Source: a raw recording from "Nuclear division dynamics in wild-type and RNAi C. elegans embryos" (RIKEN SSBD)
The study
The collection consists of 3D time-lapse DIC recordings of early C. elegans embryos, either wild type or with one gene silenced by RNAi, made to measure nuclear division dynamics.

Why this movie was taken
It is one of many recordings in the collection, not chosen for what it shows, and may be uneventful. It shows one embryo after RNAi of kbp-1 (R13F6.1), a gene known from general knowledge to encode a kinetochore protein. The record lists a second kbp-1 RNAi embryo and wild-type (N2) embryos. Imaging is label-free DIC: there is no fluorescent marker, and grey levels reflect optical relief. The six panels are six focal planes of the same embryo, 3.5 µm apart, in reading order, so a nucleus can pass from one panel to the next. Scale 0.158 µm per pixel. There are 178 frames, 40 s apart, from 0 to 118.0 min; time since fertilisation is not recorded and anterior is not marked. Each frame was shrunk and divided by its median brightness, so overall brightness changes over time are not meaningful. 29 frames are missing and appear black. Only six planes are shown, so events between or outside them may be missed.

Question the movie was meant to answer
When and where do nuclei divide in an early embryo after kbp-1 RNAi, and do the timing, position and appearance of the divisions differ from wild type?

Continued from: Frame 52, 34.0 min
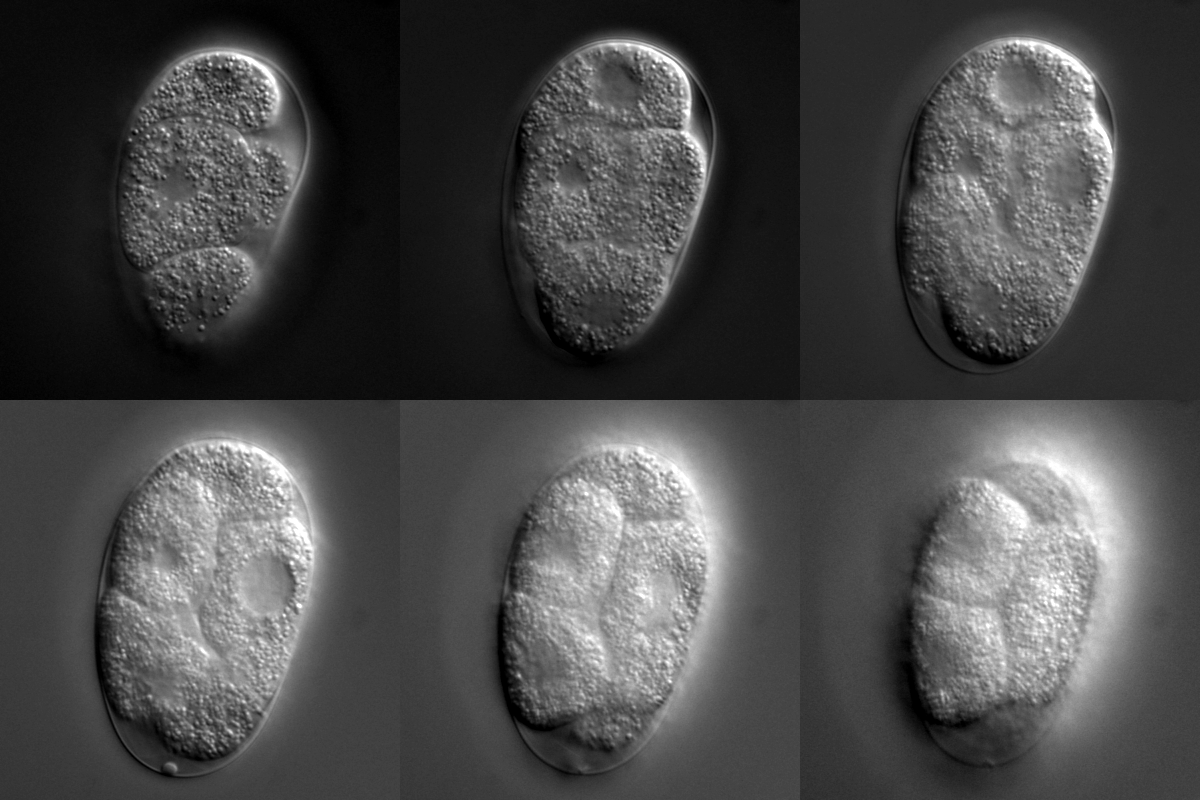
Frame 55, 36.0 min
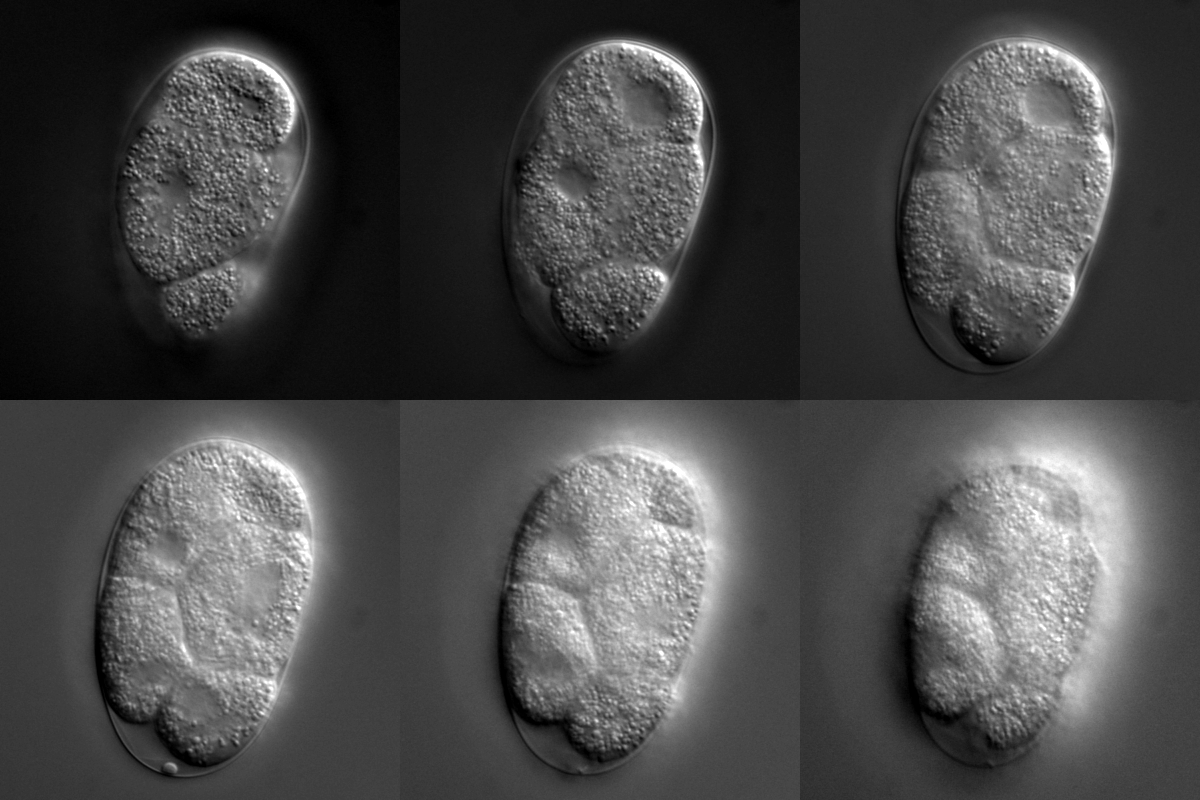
EMS now enters mitosis while P2 stays in interphase. EMS's nucleus is still round at 34.7 min, then loses its sharp rim and becomes a faint, ill-defined clear zone by 35.3–36.0 min, consistent with envelope breakdown. This is about 3 min after breakdown in the AB cells, roughly the wild-type order. P2 keeps an intact nucleus, though it becomes more oval and shifts toward the EMS side.

The AB daughters complete their separation: a clear boundary and a notch at the eggshell now divide the ABa sisters in the third and fourth planes. Both ABp daughters show small clear areas, sharpest in the upper one, probably re-forming nuclei. The deep ABp daughter spreads posteriorly and P2 shrinks to a corner in the fifth plane. Post-mitotic relaxation and adhesion probably drive this spreading.

No fragmented nuclei are apparent, but the AB nuclei are too small and blurred to exclude missegregation after kbp-1 RNAi. EMS's spindle orientation is not yet clear.

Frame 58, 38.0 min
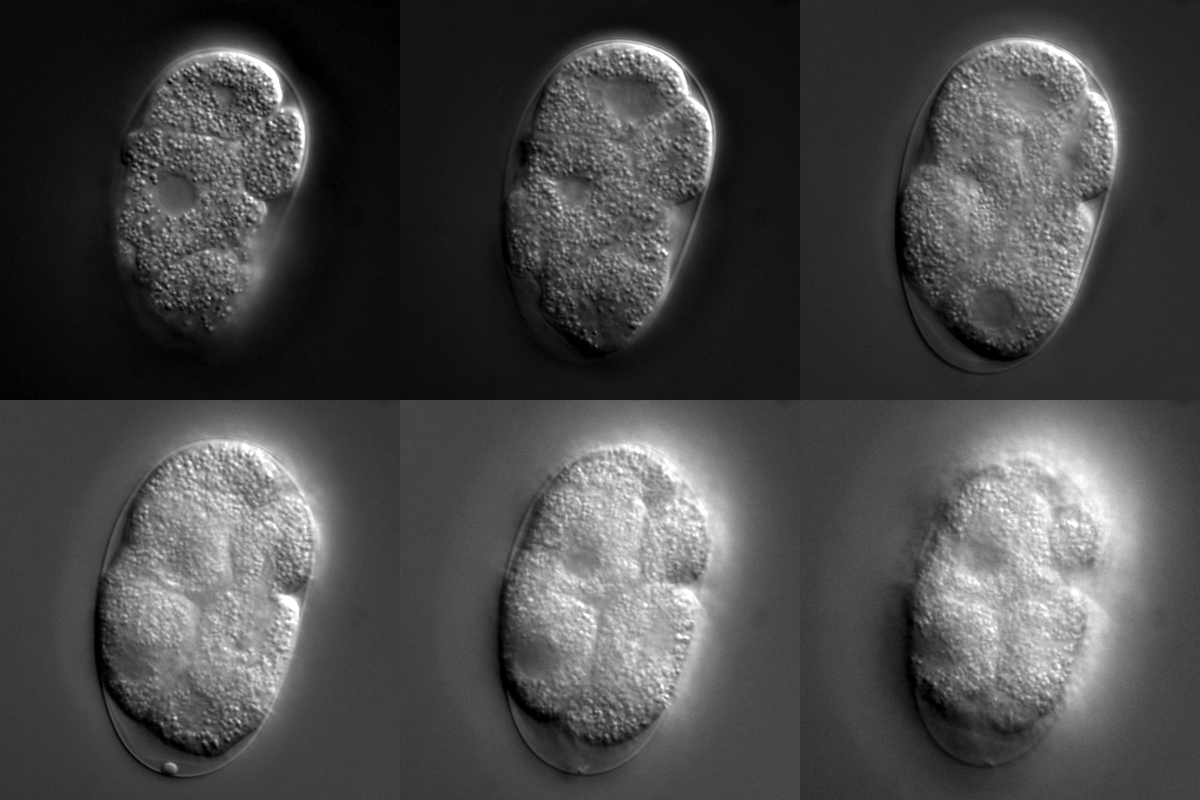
EMS has divided, giving an anterior daughter, probably MS, and a posterior one beside P2, probably E. A notch appears on EMS's free flank in the uppermost plane by 37.3 min, and by 38.0 min it reaches the middle and deep planes, with a boundary running inward. Cytokinesis therefore looks nearly complete. This resolves the spindle question: it lay roughly anterior–posterior, the wild-type orientation that depends on Wnt and Src signals from P2. Daughter fates cannot be read from DIC.

Furrowing comes about 2 min after probable envelope breakdown, giving no sign of mitotic delay. P2 still shows a smooth, round nucleus, now clearest one plane higher, so it continues to lag.

The AB daughters rebuild their nuclei. The upper ABp daughter's grows from a small clear area into a round, sharp-edged disc, and the deep sisters have broader clear zones. One main nucleus per cell argues against gross missegregation, but EMS's daughters cannot be judged until their envelopes re-form.

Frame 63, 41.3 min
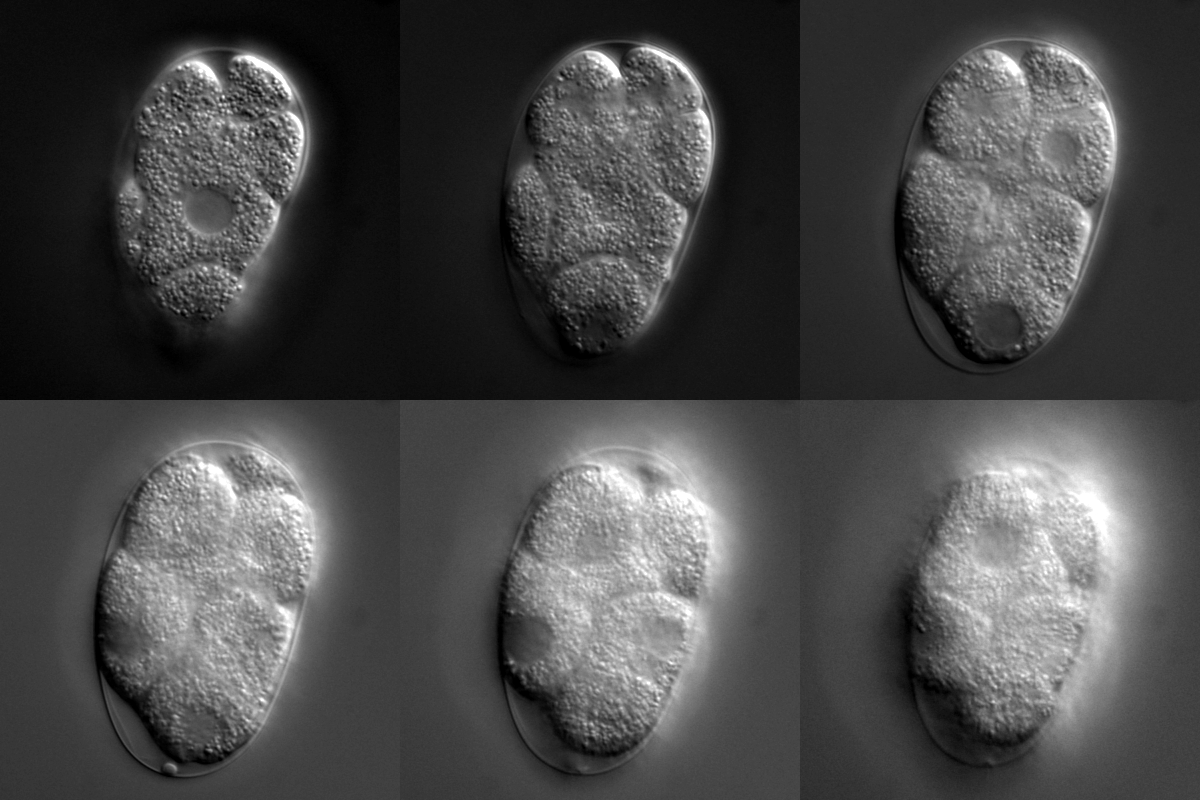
P2 now divides, bringing the embryo to about eight cells. Its broad nucleus flattens and fades after 38.7 min, consistent with envelope breakdown. A furrow enters from the posterior eggshell by 40.7 min and is deep through several planes by 41.3 min. This follows EMS by roughly 3 min, with no obvious mitotic delay. The daughter beside E is probably P3 and the one toward the ABp side C, the wild-type order that keeps the germline next to gut precursors. Complete closure is uncertain.

EMS's daughters can now be judged: E builds a round, sharp-edged nucleus in the third plane, and MS a fainter one deeper. Nuclei also enlarge in the AB daughters. One main nucleus per older cell again argues against gross missegregation after kbp-1 RNAi, without excluding small micronuclei.

The upper ABp daughter, probably ABpl, shifts its nucleus ventrally and slightly anteriorly, while a deep neighbour, probably ABar, expands into the second plane, consistent with wild-type left–right rearrangement.

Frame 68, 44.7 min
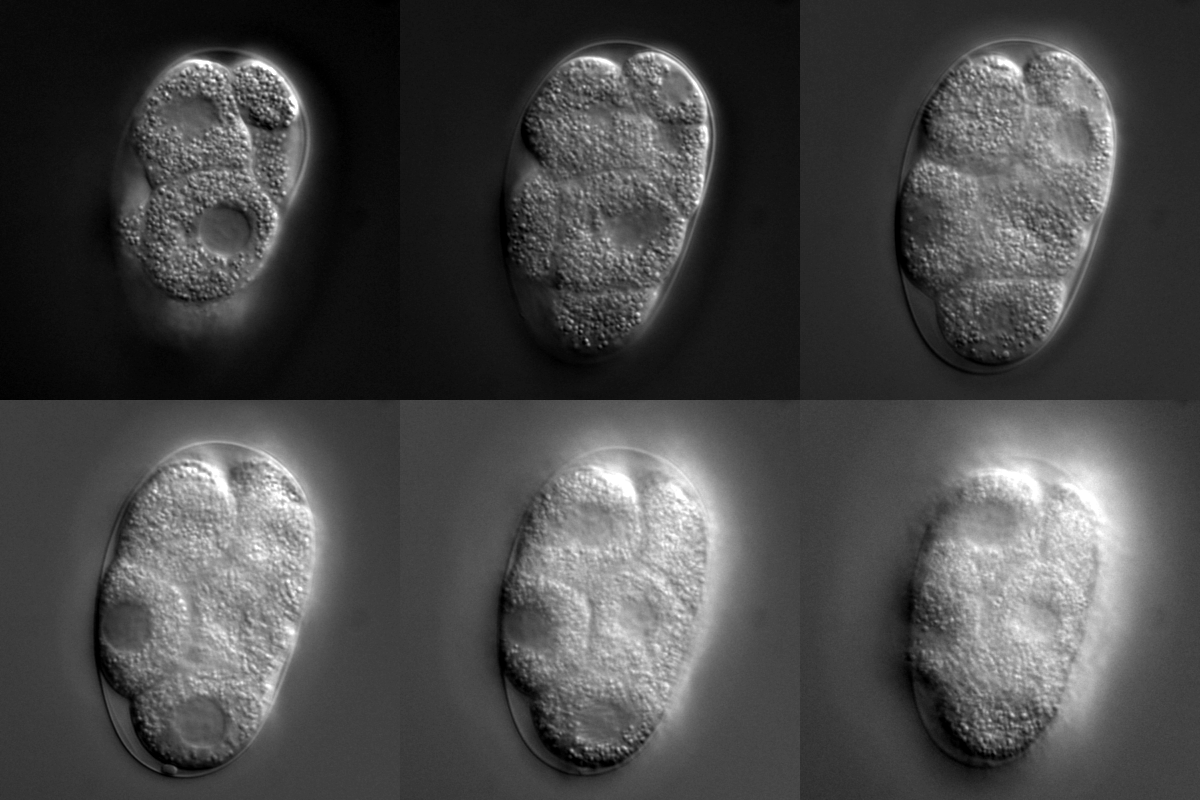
P2's daughters have separated and re-entered interphase, completing the eight-cell stage. The upper-plane boundary between C and P3 is closed by 42.0 min, resolving the earlier uncertainty. A faint nucleus is recognisable in C by 42.7 min and becomes a broad, smooth disc; P3 has a smaller clear nucleus by 44.7 min. C also looks larger than P3, consistent with retained germline polarity.

Meanwhile, the blastomeres rearrange without dividing. ABpl's rounded front spreads anteriorly over ABal, which leaves the uppermost plane as its nucleus becomes clearest in the fourth. ABpl's nucleus keeps moving ventrally and anteriorly, while E's flank withdraws from the top plane and MS's nucleus moves deeper and inward. In wild type, chiral cortical actomyosin flows and changing contacts contribute to similar movements, so they probably act here.

The AB nuclei stay intact and large, probably approaching the next mitosis. Each of the eight cells shows one main nucleus, so gross missegregation after kbp-1 RNAi remains unsupported; small micronuclei or aneuploidy could still escape DIC.

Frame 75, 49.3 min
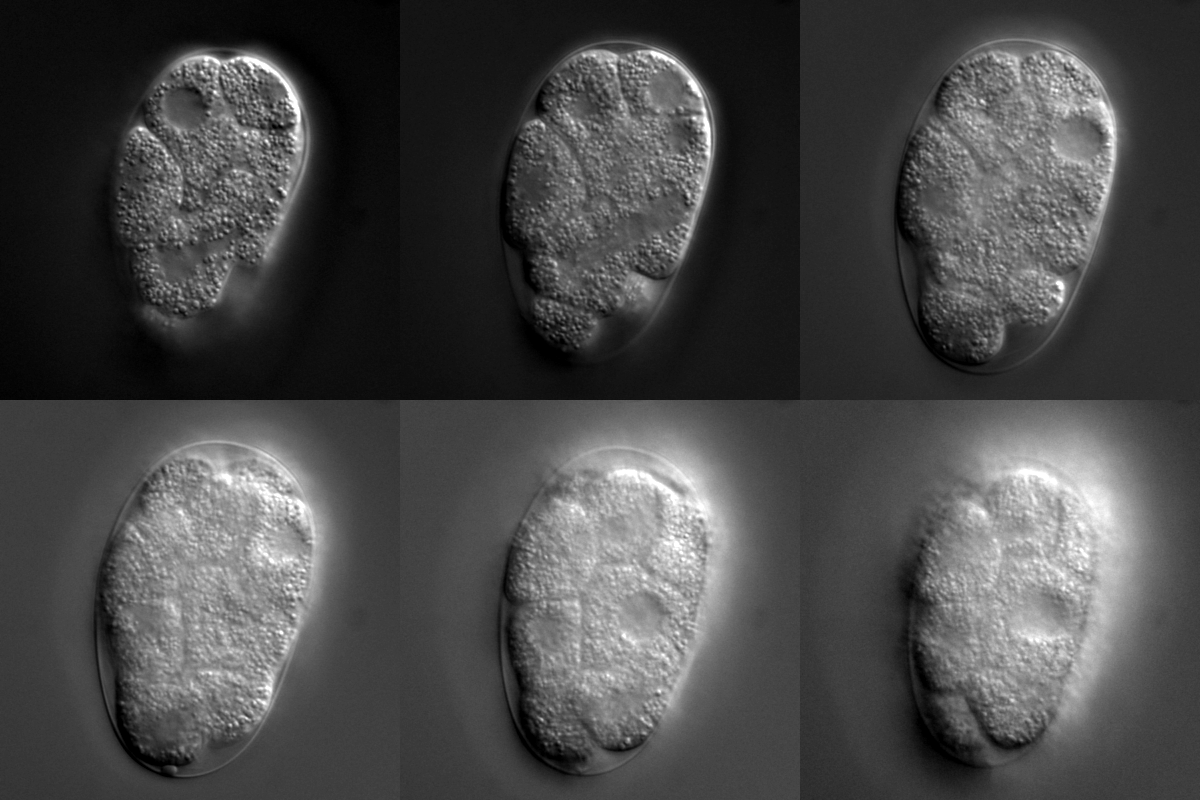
The AB lineage enters its next mitotic round, taking the embryo from eight toward about twelve cells, while the P1 descendants wait. ABpl shows it best: its nucleus loses its rim at 46.0–46.7 min, granules invade the clear area, and a granule-poor band, probably the spindle region, crosses the cell by 48.0–48.7 min. By 49.3 min a notch from the eggshell side begins to separate its daughters, about 3 min after breakdown, so no mitotic delay is apparent.

ABal, ABar and ABpr lose their nuclear outlines at nearly the same time, and new boundaries in the deeper planes suggest they have divided too, though some furrows lie out of view. ABar first bulges into the uppermost plane.

C, P3, E and MS keep distinct nuclei, preserving the wild-type AB-first order. The roughly 15 min since the previous AB division is also close to wild type. Most new AB nuclei are too faint to judge segregation after kbp-1 RNAi.

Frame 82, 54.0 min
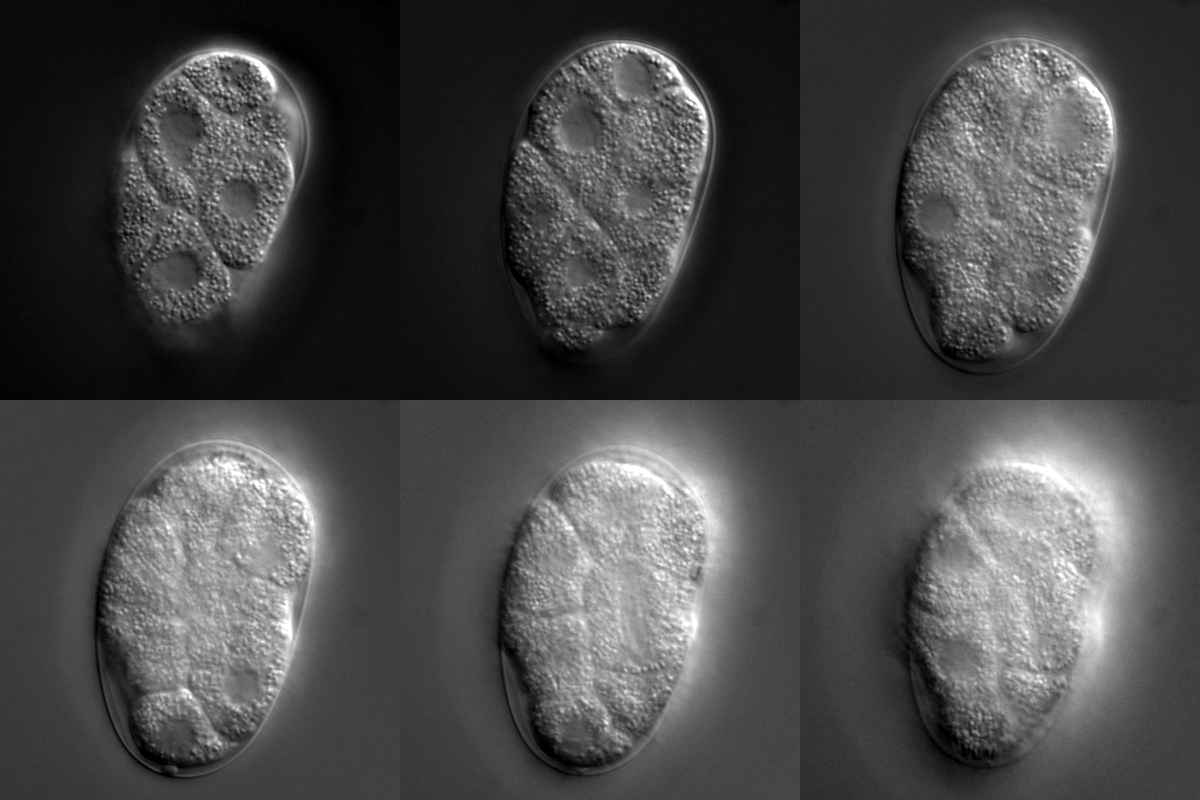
The four AB cells complete their division and rebuild nuclei, giving about twelve cells, and mitosis then passes to MS and probably E. ABpl's daughters show small clear nuclei by 50.7 min, which grow into sharp-edged discs by 53.3–54.0 min. A clear boundary now separates these cells. Single nuclei also emerge in the dorsal and deep cells, probably ABpr, ABal and ABar progeny, so gross missegregation after kbp-1 RNAi remains unsupported.

MS loses its round nucleus between 52.0 and 53.3 min, leaving a broad clear zone that lengthens roughly anterior–posterior by 54.0 min, consistent with envelope breakdown and spindle assembly. E's outline blurs at about 53.3–54.0 min, suggesting that it follows closely, while C and P3 keep intact nuclei. This preserves the wild-type order; neither MS nor E has visibly furrowed.

C also stretches anteriorly along ABpl's progeny, and posterior notches close, probably through adhesion and cortical relaxation.

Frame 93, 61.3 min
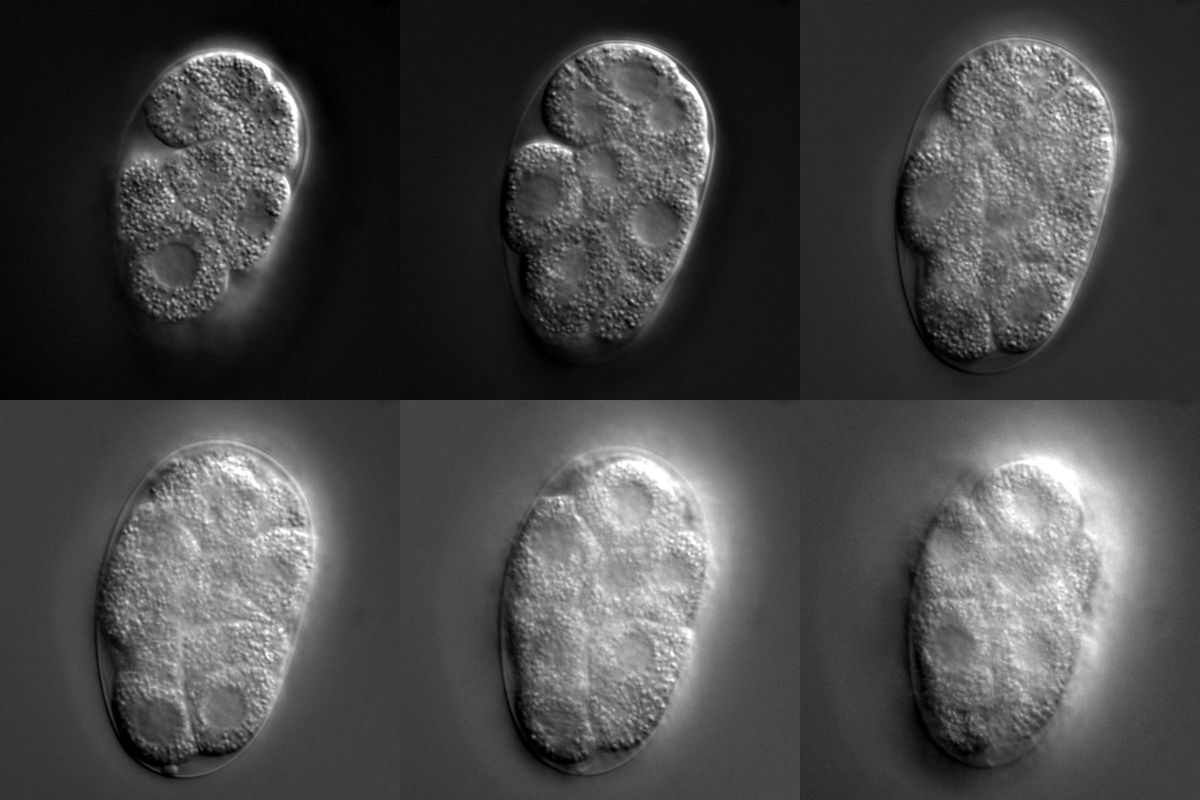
Division passes through the P1 descendants, MS first, then E and C, taking the embryo from about twelve to about fifteen cells. MS completes anaphase along its roughly anterior–posterior spindle: a notch enters its ventral flank in the deep planes by 55.3 min, and a boundary crosses the cell by 56.7 min. A second ventral notch, further posterior, probably marks E's division at about 56.7–57.3 min, although its furrow is less clear.

C's round nucleus then elongates into a clear band by 57.3–58.7 min, consistent with breakdown and an anterior–posterior spindle. C has divided by 61.3 min, with two small, separate nuclei. Breakdown to division takes roughly 3 min, so mitotic delay is still not apparent. P3's clear area broadens and loses definition, possibly signalling mitotic entry.

The AB nuclei remain in interphase and enlarge. A dorsal cell, probably ABpr progeny, rounds upward behind a deepening notch. No fragmented nuclei are obvious, but E's daughters and C's young nuclei are too indistinct to exclude missegregation after kbp-1 RNAi.

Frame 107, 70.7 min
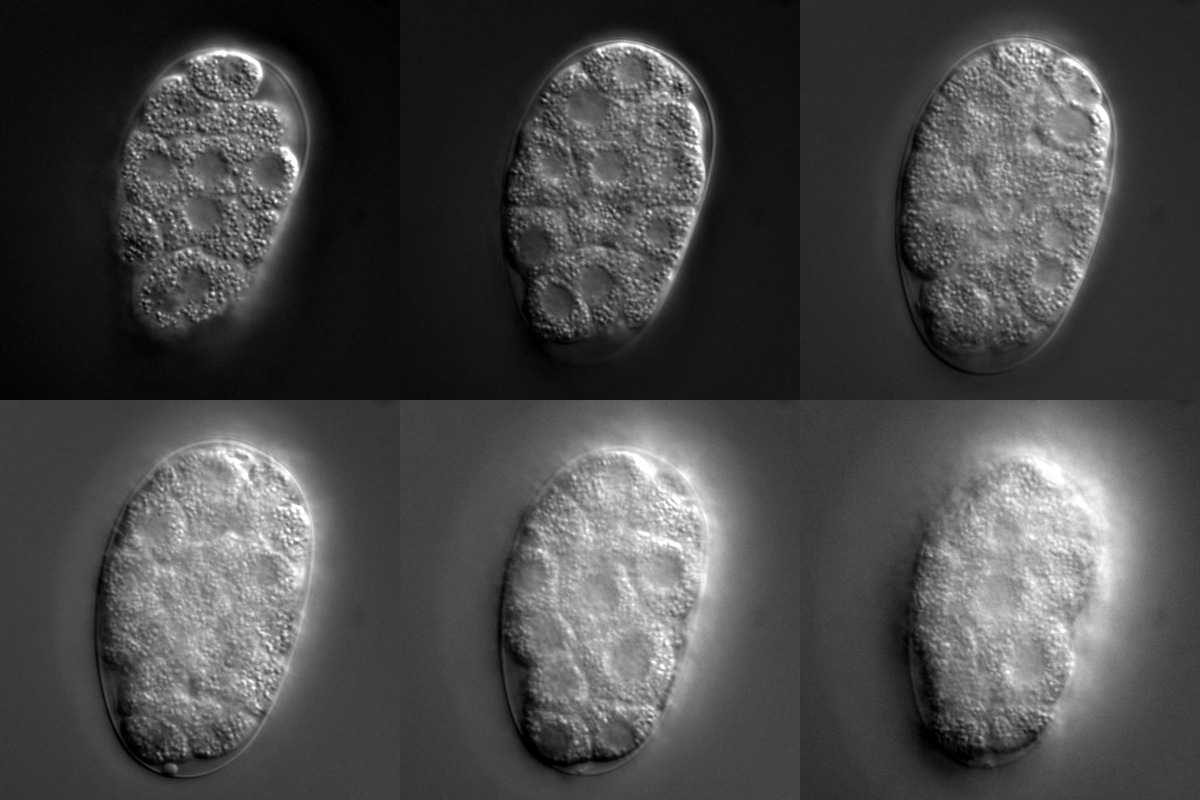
The AB lineage passes through its fourth division, from eight toward sixteen cells, and P3 divides in the same few minutes, bringing the embryo to about 24 cells. In the uppermost plane, the anterior AB cell's large nucleus loses its outline between 62.7 and 63.3 min, probably at envelope breakdown. By 66.0 min smaller, rounded cells occupy this region, and by 69.3–70.7 min adjacent round nuclei have re-formed there. Cells along the flanks and upper surface change at nearly the same time, so AB synchrony persists. About 16–17 min separates this round from the last, with no obvious mitotic delay.

P3, against the posterior eggshell in the second plane, draws out into a clear band by 65.3–66.0 min. It leaves a dorsal-posterior daughter with a round nucleus by about 68 min, probably D, and a smaller ventral cell with a small nucleus by 69.3 min, probably P4, next to E's posterior daughter. This small ventral cell suggests that the germline keeps its unequal division and its place beside the gut precursors. The probable E daughters show single round nuclei near the ventral flank, and deep MS nuclei stay intact.

Single, smooth nuclei in the clearest new cells again argue against gross missegregation after kbp-1 RNAi; small micronuclei remain possible.

